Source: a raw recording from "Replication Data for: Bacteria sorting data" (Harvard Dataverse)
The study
Deterministic lateral displacement (DLD) uses a microfluidic pillar array to sort particles carried by flow according to their effective size. The deposit holds the videos and images of group A Streptococcus taken inside the authors' device 1 and in batch. The species is non-motile, so movement is passive; whether the bacteria were alive is not recorded.

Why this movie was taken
It is one of several short clips of passages along pillar rows; others show two outlets and an outlet reservoir. The authors cropped it to about two rows, apparently in the section with the first critical diameter. Flow runs left to right. The large fixed circles are pillars; small moving objects are inferred to be bacteria or clusters. Top: transmitted light (probably brightfield), no fluorescent marker. Bottom: the same frames, lightly smoothed, with static background and pillar vibration subtracted; mid-grey is no change, dark and bright are optical contrast, and faint pillar outlines are artefacts. All 61 frames are shown, JPEG-compressed and enlarged 2x. The file name gives 40X; strain, flow rate, pixel size and frame interval are unknown. No stimulus is recorded.

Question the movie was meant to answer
What path does an object carried by the flow take relative to the pillars and rows, and do its shape and orientation change on the way?

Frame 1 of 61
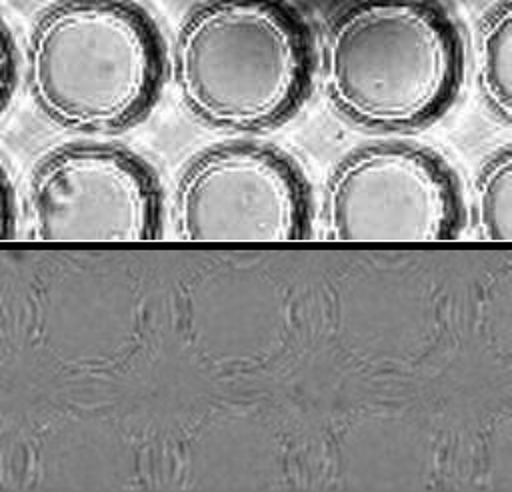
Group A Streptococcus (*S. pyogenes*) is a non-motile coccus, known from other work to be just under a micrometre across. It divides in successive parallel planes, and daughters often stay joined by unsplit septal wall, so a suspension can hold single cells, pairs, chains and clumps. Here that growth habit becomes a physical trait, because cells without motility go where laminar flow carries them. In deterministic lateral displacement, an object whose effective radius fits within the thin stream beside a pillar zigzags with the flow, whereas a larger one is pushed out of that stream at each pillar and bumps along the tilted rows. A chain can behave as small or large depending on whether it aligns, tumbles or bends, so the test is which path an object takes and whether it keeps its shape and orientation.

At this moment the visible lanes and gaps carry no clear cell or chain: the background-subtracted view is nearly uniform between pillars. A dark smudge at the upstream end, above the upper row, may be an object arriving, but one frame cannot show motion. The small speck between the rows and the material on the lower upstream pillar could be debris or stuck bacteria; neither can yet be identified.

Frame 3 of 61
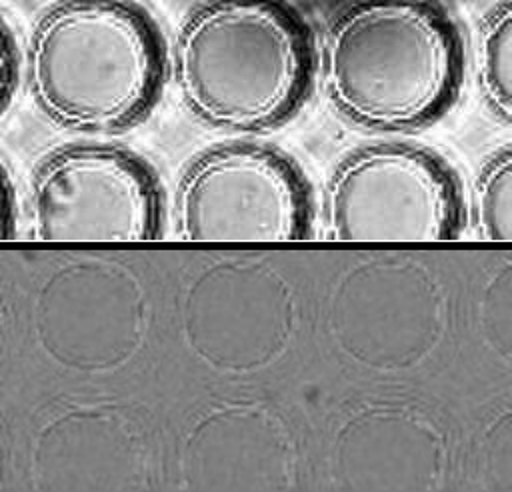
Two objects are now being carried downstream. One lies in the open pore between the upper and lower rows, a short way upstream of the stationary speck. The other is the smudge above the upper row, which advances with the flow. Each moves only about a twentieth of the pillar spacing per frame, without clear sideways displacement. Both are probably streptococcal cells or small clusters, with drag alone setting their pace in this non-motile species.

The object between the rows darkens from a faint patch to a compact spot. It may be rising or sinking into focus, or a short chain may be turning to overlap its cells along the light path; growth is far too slow to explain this. So little travel cannot yet separate zigzag from bump mode.

The first note called the lanes clear, but a faint trace of this object was probably already there. The speck and the material on the lower pillar stay put, so they are attached or debris.

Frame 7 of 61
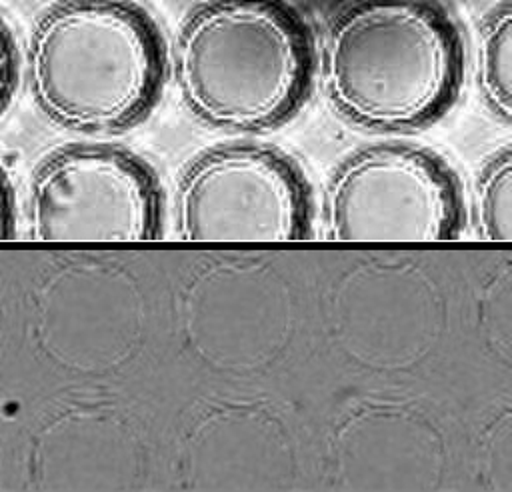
Flow now brings a third object, probably a streptococcal cell pair or small clump, into the lane between the rows, hugging the lower row. It stays compact, slightly oblong and in strong contrast, so it lies nearer focus or carries more material than the others. It advances about a twentieth of a pillar spacing per frame, almost straight.

The first lane object has slid from the open pore to the leading shoulder of the next lower pillar, passing beside the fixed speck without dislodging it or stopping. It changes from a compact spot to a fainter, oblique streak, downstream end tipped toward the upper row. That would fit a short chain turning in the shear near the pillar, but defocus could blur a clump similarly. A very faint spot seems to trail it. The smudge above the upper row fades near the cropped edge and is lost.

No object has yet switched lanes, so bump and zigzag remain open.

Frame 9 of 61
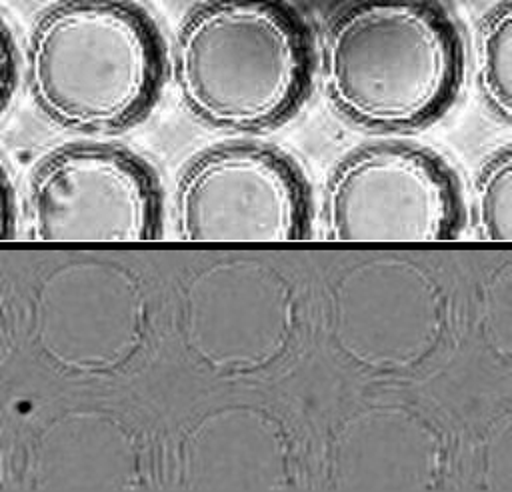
The compact cell pair or clump is still carried passively, nearing the shoulder of the first full lower pillar at the same pace, about a twentieth of a pillar spacing per frame. Its path tilts very slightly toward the upper row, as expected where streamlines curve around a pillar. That is not yet a bump, because a small particle following the fluid would do the same here. It stays whole and dense, while its slightly tipped long axis comes closer to the flow direction. A short streptococcal chain or pair could be rotating in the shear, but the object is too small in the image to be sure.

The faint trailing spot noted earlier keeps moving downstream at a similar speed, supporting a real, probably out-of-focus cell or small cluster. The oblique streak ahead of it fades over the next lower pillar, probably from lost focus or residual pillar contrast, so its orientation can no longer be followed. Another weak spot in the pore farther downstream remains uncertain.

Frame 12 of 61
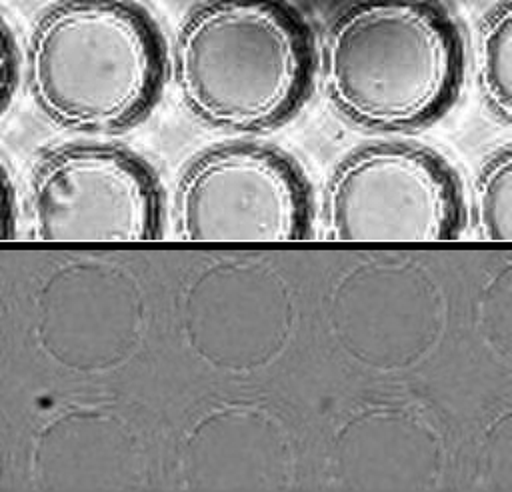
The flow is now carrying the compact cell pair or clump onto the leading shoulder of the first full lower pillar, still at about a twentieth of a pillar spacing per frame and drifting slightly toward the upper row. It travels within roughly its own width of the pillar outline, so this is where its effective radius begins to matter. The pillar's blurred rim hides whether it touches, and it has not slowed or stuck. The roundish body becomes slightly longer along the flow and fainter by the end. A pair or short chain could be aligning with the faster flow entering the narrow gap, although rim contrast could also distort it.

The faint trailing cell or cluster lags at about three-quarters of that pace as it nears its own lower pillar, probably on a slower streamline. It becomes a weak oblique smear where the earlier object did, which weakens my chain-turning reading: pillar optics might produce that shape in both. Neither has changed lanes.

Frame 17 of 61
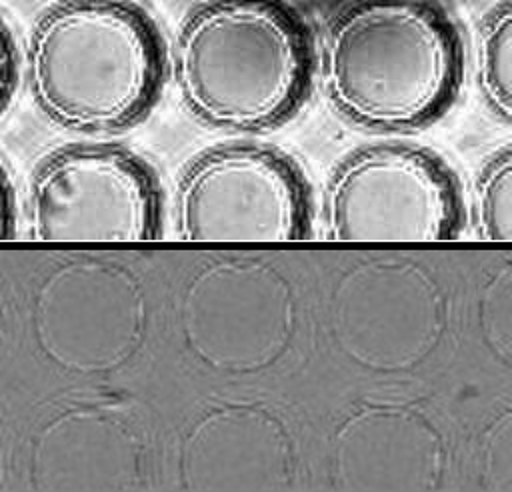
The compact cell pair or clump has now passed through the narrow gap between an upper and a lower pillar, keeping to the same side of the lower pillar. It speeds up from about a twentieth to roughly a tenth of a pillar spacing per frame, then slows slightly toward the exit. A non-motile coccus is expected to do this, because the same fluid runs faster where its passage narrows. Its path rises slightly toward the upper row, then levels, with no sign of sticking. One such passage could be a bump or the straight part of a zigzag. The striped, stretched outline mixes with residual pillar contrast, so it does not show a chain opening or breaking.

Downstream, an oblique patch emerges beyond the third lower pillar, probably the first lane object, still between the rows. Its earlier fading was therefore likely optical. The slower trailing object reaches that pillar's shoulder and is lost from view.

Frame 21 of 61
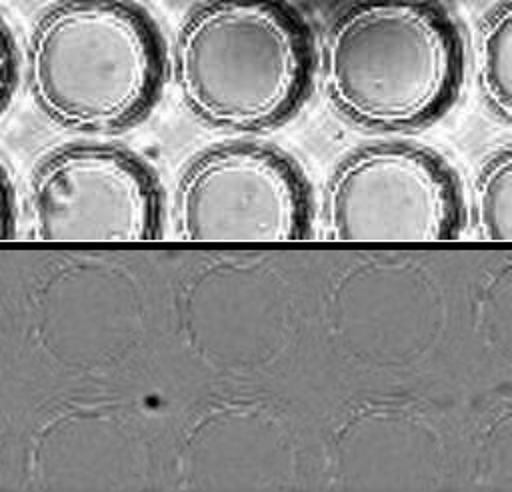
The compact cell pair or clump leaves the gap and slows as the flow spreads into the wider pore, from about a tenth to a twentieth of a pillar spacing per frame. It also sinks toward the lower row, reversing its rise on entry, as streamlines closing behind a pillar would carry it. The over-and-down path is not quite symmetrical, however: at the same distance past the crest the object lies about a fiftieth of a pillar spacing farther from the lower row than it did on the way in. A zigzag step would bring it out nearer that row, so the outward shift leans toward a push from the pillar. It is only a fraction of the object's width, and unevenness in the array or local flow could also cause it. The next lower pillar will be more telling.

Away from the pillar rim, the striped streak resolves into one dense, nearly round spot. The stretching was therefore probably mostly optical. A short chain turning end-on could look the same, but nothing has visibly broken off.

Downstream, the first lane object nears the following lower pillar, rising slightly, still between the rows. Two very faint patches follow; one may be the slower trailing object re-emerging. A smudge is again advancing above the upper row at the cropped edge, possibly the object noted as lost.

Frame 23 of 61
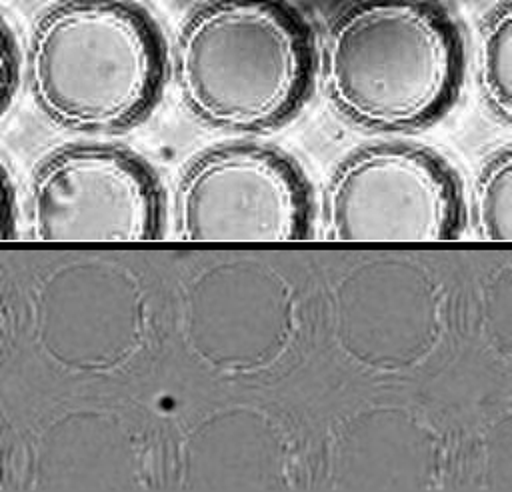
The compact cell pair or clump is now crossing the middle of the pore, opposite the side opening between two neighbouring lower pillars. Here some of the fluid next to the pillars may turn into that opening, and an object on those streamlines would zigzag down with it. The object instead continues downstream at about a twentieth of a pillar spacing per frame, and its drift toward the lower row has shrunk to almost nothing. It has not entered the opening, but whether it stays in the lane depends on which side of the next lower pillar it passes.

It remains a dense, round spot with a pale halo that is probably diffraction, with no visible tumbling, stretching or break-up. This supports a compact body, though a pair or short chain seen end-on remains possible.

The first lane object has probably been carried out of view, and the faint patches behind it are barely traceable. The smudge above the upper row keeps advancing, slightly more slowly.

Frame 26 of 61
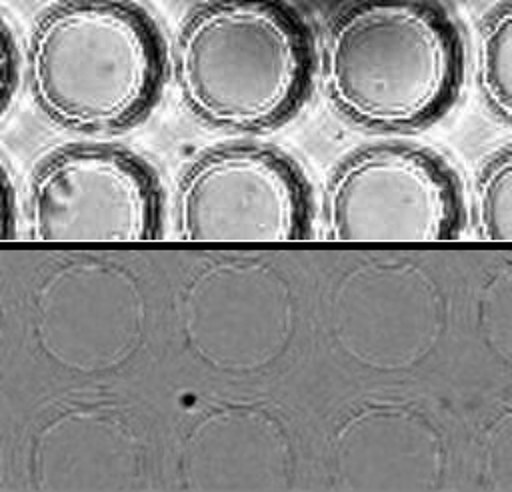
The flow is now carrying the compact cell pair or clump past the side opening and onto the leading shoulder of the second full lower pillar, so it is staying in its lane. It keeps a pace of about a twentieth of a pillar spacing per frame, and its path turns from nearly level to slightly rising toward the upper row, much as at the previous pillar. Fluid parting around the pillar would produce this rise, and a push from the pillar's surface could add to it; nothing here separates the two. Staying for a second pillar fits bumping, but a small object also passes several pillars between zigzag steps.

The body stays dense and whole, becoming slightly oblong with its downstream end tipped toward the upper row. A pair or short chain could be starting to turn in the shear, though the nearby pillar rim may distort it.

Downstream, two faint patches become a little clearer beyond the third lower pillar, probably out-of-focus cells or clusters. The smudge above the upper row fades from view.

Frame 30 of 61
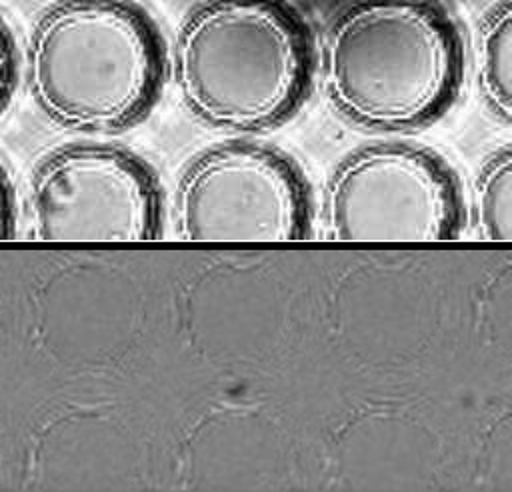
The flow has now squeezed the compact cell pair or clump into the narrow gap above the second full lower pillar, where it passes over the pillar's crest. Its pace rises from about a sixteenth to a tenth of a pillar spacing per frame while its path climbs slightly toward the upper row. That repeats the first gap and supports passive carriage by fluid speeding up where its passage narrows. It neither stalls nor sticks, and it stays in its lane, but the climb still cannot separate a bump from plain streamline following.

The dense round spot fades and becomes an oblique streak, downstream end toward the upper row. A pair or short chain might be tilting in the shear, but the similar distortion at the first pillar, reversed afterwards, makes an optical cause more likely.

Downstream, the two faint patches advance together, keeping their separation, at roughly four-fifths of the pace the compact object had in the open pore. Being blurred and a little slower, they are probably cells or clusters away from the focal plane, perhaps nearer the channel floor or roof where flow is slower. So small a difference could also come from where they lie across the lane.

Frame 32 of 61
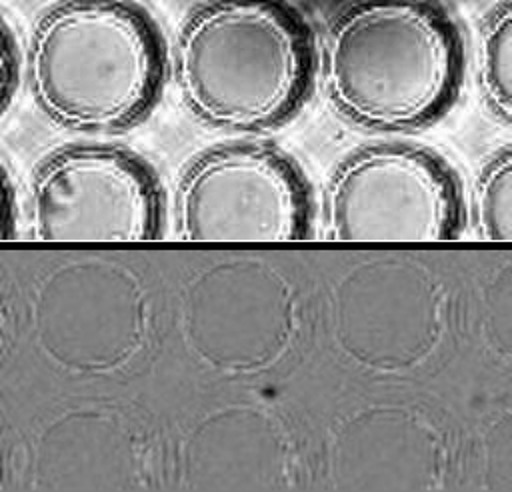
The flow is now carrying the compact cell pair or clump over the crest and onto the trailing shoulder of the second full lower pillar. It is still in its lane and moving near top speed, about a tenth of a pillar spacing per frame. Its climb has levelled and a very slight sinking toward the lower row begins, as at the first gap. A non-motile object carried by fluid that closes in behind a pillar would move this way, and there is no sign of sticking.

Just past the crest the oblique streak loses its upward tip, then becomes a dense, short oval nearly in line with the flow. A streptococcal pair or short chain could be rotating in the shear, but the return of contrast away from the narrowest point again favours pillar optics. No piece has visibly broken off.

The two faint patches move together toward the next lower pillar at about a third of its present pace. Most of that contrast arises because the compact object is in a fast gap while they are in a wide pore, where it too moved at less than half its gap speed, so it says little about their depth.

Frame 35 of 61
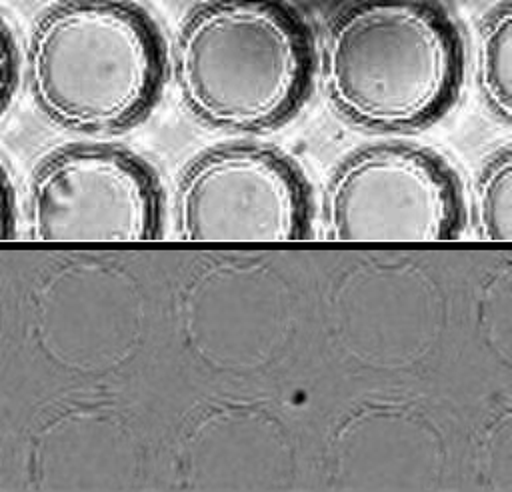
The compact cell pair or clump leaves the second gap and slows as the flow spreads into the next pore, from about a thirteenth to a sixteenth of a pillar spacing per frame. It sinks slightly toward the lower row behind the pillar and now reaches the mouth of the next side opening. This repeats the slowing and sinking behind the first pillar, as expected for a non-motile coccus carried by a repeating flow pattern. It is still in its lane, and this opening is its next chance to zigzag.

The body goes from a short oval along the flow to a dense, nearly round spot as it clears the pillar rim. The same recovery as before favours optical distortion over a chain tumbling, although a small turn of a pair cannot be excluded. Nothing visibly breaks off.

Downstream, the leading faint patch is lost near the edge of view, while the other rises slightly and fades at the next lower pillar's shoulder, still slower than the compact object.

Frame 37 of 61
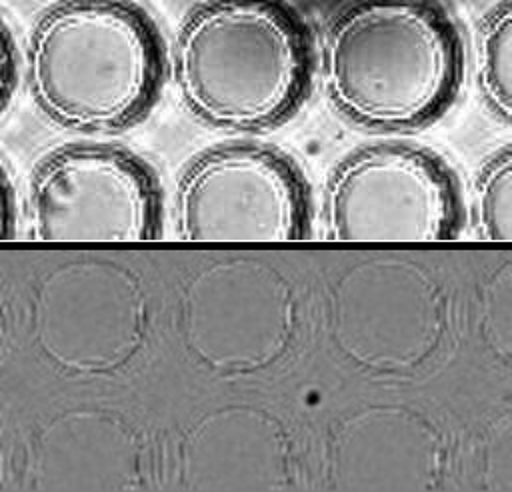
The compact cell pair or clump has reached the middle of the second pore, facing the side opening between the second and third lower pillars, and the flow is carrying it across instead of into that opening. Its pace settles at slightly under a twentieth of a pillar spacing per frame, where the fluid has spread widest, and its sinking toward the lower row has nearly stopped. Relative to the row, it crosses about a fortieth of a pillar spacing farther from the lower pillars than it crossed the previous pore. An object being drawn down toward a zigzag step should move the other way, so this small outward shift favours bumping, although uneven pillars or local flow could produce it. It is still about level with the crest of the next lower pillar, so fluid parting there, perhaps with a push from the pillar itself, must lift it if it is to stay in the lane.

The body stays dense but is no longer quite round: it is about a fifth longer than wide by the end, its long axis oblique with the downstream end toward the upper row. In the first pore it was rounder. A pair beginning to turn in the shear would fit, though the difference is small and a focus change could contribute.

The remaining faint patch downstream can no longer be traced.

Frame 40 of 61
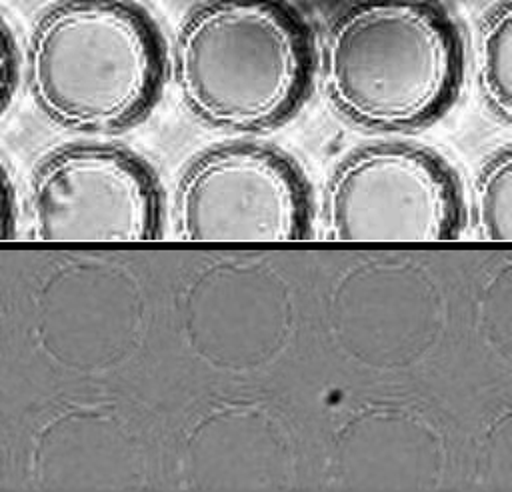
The flow has now carried the compact cell pair or clump past the second side opening and onto the leading shoulder of the third lower pillar, so it stays in its lane for a third pillar. It keeps about a twentieth of a pillar spacing per frame, and its path turns from nearly level to rising very slightly toward the upper row, as at the second pillar. Three similar approaches in a row fit bump mode better than before, but a small object between zigzag steps could still do this.

The dense body becomes slightly oval, downstream end tipped toward the upper row. The tilt begins while the object is still in the open pore, so pillar optics alone explain it less well; a pair could be turning in the shear. It also passes close beside the fixed speck, without stopping or dislodging it, and their overlapping diffraction could exaggerate the tilt.

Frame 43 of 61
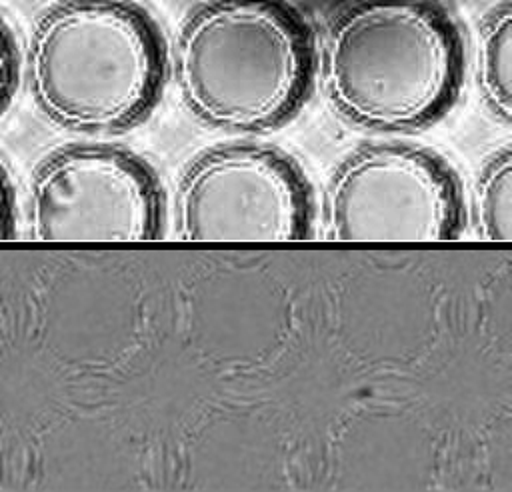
The flow is now drawing the compact cell pair or clump off the leading shoulder of the third lower pillar and into the narrow gap. It speeds up steadily, from roughly an eighteenth to a twelfth of a pillar spacing per frame, while rising slightly toward the upper row. This is the third such acceleration and climb, as expected for a non-motile coccus carried by fluid through a repeating constriction. The object stays in its lane and does not stick, though the climb still cannot separate a bump from streamline following.

The oblique oval fades and flattens until it lies nearly along the flow. Its tilt outlasts its passage by the fixed speck, which stays attached, so overlap with the speck is a weaker explanation than I suggested. A pair could be turning into line with the accelerating fluid, but the loss of contrast near the rim, here with stronger residual pillar vibration, means optical distortion remains possible. Nothing visibly breaks off.

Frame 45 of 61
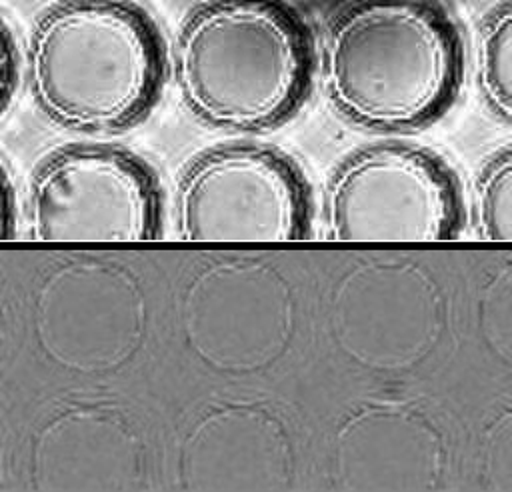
The flow has now carried the compact cell pair or clump through the narrowest part of the third gap, to about the crest of the third lower pillar. It speeds up from roughly a twelfth to a tenth of a pillar spacing per frame, matching its top speed in the first two gaps, as expected for a passive coccus in a repeating constriction. It does not stall or stick, and it is still in its lane.

The dense body first thins into a faint streak along the flow, then becomes a stack of pale and dark bands across the gap. The residual pillar vibration I noted last time has weakened, so the banding more likely comes from light diffracting between the cells and the closely spaced pillar edges. It is not evidence of a chain splitting or lining up side by side. The object's orientation and its distance from the pillar cannot be read here, so bump and streamline following remain unseparated.

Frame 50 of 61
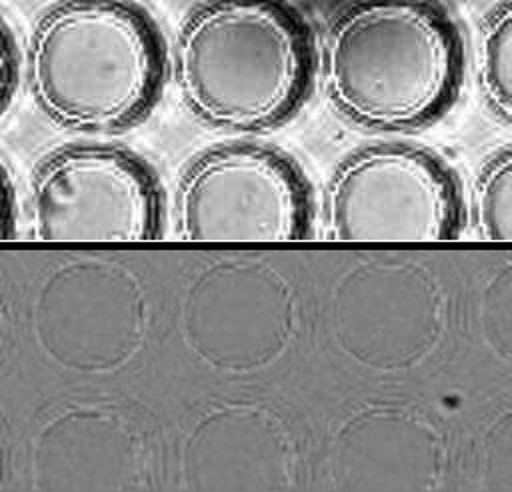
The flow has carried the compact cell pair or clump out of the third gap and down the trailing shoulder of the third lower pillar, to the mouth of the next side opening. Its pace falls from about a tenth to a twentieth of a pillar spacing per frame, and it sinks toward the lower row as the fluid spreads and closes in behind the pillar. This exit differs from the first two. There the object came out slightly farther from the lower row than it went in; here it is about a thirtieth of a pillar spacing nearer than at the matching point on its approach. That could be the first part of a zigzag step, a weaker push from this pillar, or local unevenness in the array. The coming opening will decide whether it keeps its lane.

The bands in the gap give way to a thin streak, then a short oval and a dense, compact spot away from the narrowest part. That recovery strengthens the diffraction reading and shows no lasting break-up or chain opening. The downstream end now tips slightly toward the lower row, opposite to its tilt on approach; a pair could be following the curved flow, but rim contrast makes this tentative.

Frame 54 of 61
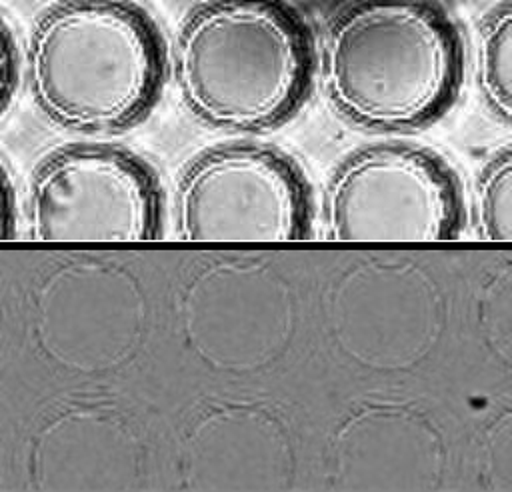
The flow has carried the compact cell pair or clump across the third side opening, between the third and fourth lower pillars, without drawing it in. Its pace eases from about a twentieth to a twenty-fifth of a pillar spacing per frame where the fluid is most spread out, and its sinking stops. It now rides about a twenty-fifth of a pillar spacing nearer the lower row than in the second pore, roughly back to its distance in the first, so its path is not exactly repeated from pillar to pillar. Crossing a third opening still fits bump mode, but the nearer pass leaves room for a small object between zigzag steps, and the fourth pillar is not yet passed.

The body loses its slight tip toward the lower row and lies as a dense oval along the flow, about one and a half times as long as wide. It looked round in the first pore and obliquely oval in the second, so this elongation well away from a pillar rim weakens the purely optical reading. A pair or very short chain now seen side-on, after turning in the shear, would fit; a focus change is possible. No piece visibly separates.

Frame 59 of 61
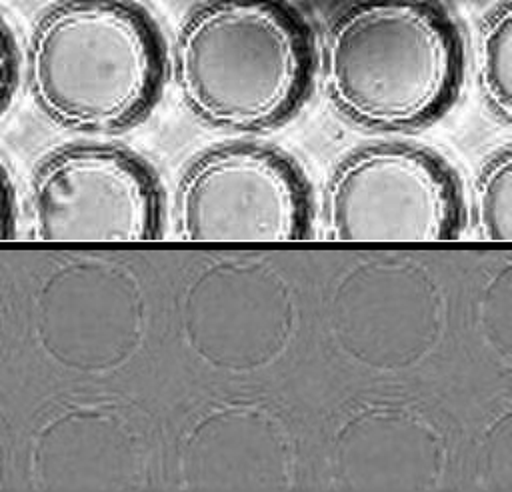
The flow has carried the compact cell pair or clump past the third side opening and onto the leading shoulder of the fourth lower pillar, then out of view by the last of these frames. Its pace recovers from about a twenty-fifth to a seventeenth of a pillar spacing per frame before the edge cuts it off, and its path rises again toward the upper row instead of turning down beside the pillar. It has therefore kept its lane past three openings. This fits bump mode, but a small coccus or pair with a longer zigzag period could do the same, and its passage over this pillar is not seen.

The dense oval fades into a weaker, drawn-out smudge as it nears the pillar rim, as at earlier approaches, so pillar optics or defocus is more likely than a chain opening. No piece visibly separates before it is cut off by the edge.

The flow is still bringing other material. A very faint spot, probably a cell or small cluster out of focus, crosses the first pore close to the lower row at about a twenty-seventh of a pillar spacing per frame, and a smudge advances above the upper row at the cropped edge. The speck and the material on the upstream pillar remain fixed.

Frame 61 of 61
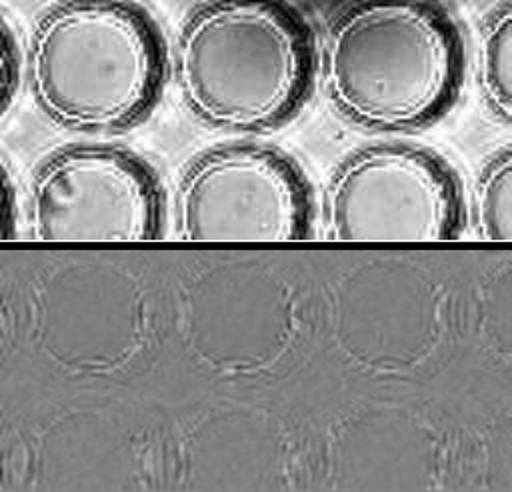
The flow still carries bacteria-sized material as the clip ends. A very faint spot, probably an out-of-focus cell or small cluster, is leaving the first pore close to the lower row and reaches the shoulder of the second lower pillar, perhaps with a fainter one behind it, and a smudge moves on above the upper row. No dense object like the earlier one is in view. The stronger arcs around the pillars come from residual pillar vibration, not arriving bacteria. The speck and the material on the upstream pillar have stayed fixed throughout, so they are stuck cells or debris that the drag of this flow did not remove.

The best-followed object, probably a streptococcal pair or small clump, rode along one lane past three lower pillars and their side openings, speeding up in each gap and slowing in each pore. That is passive carriage, as expected for a non-motile coccus. Keeping its lane fits bump mode, but its distance from the lower row varied from pore to pore and the clip is too short to exclude a zigzag with a longer period. It stayed in one piece. Its change from round to oblique to lying along the flow in successive pores hints that a pair turned, while the distortions in the gaps were probably mostly optical. Whether the cells were alive cannot be told from this motion.

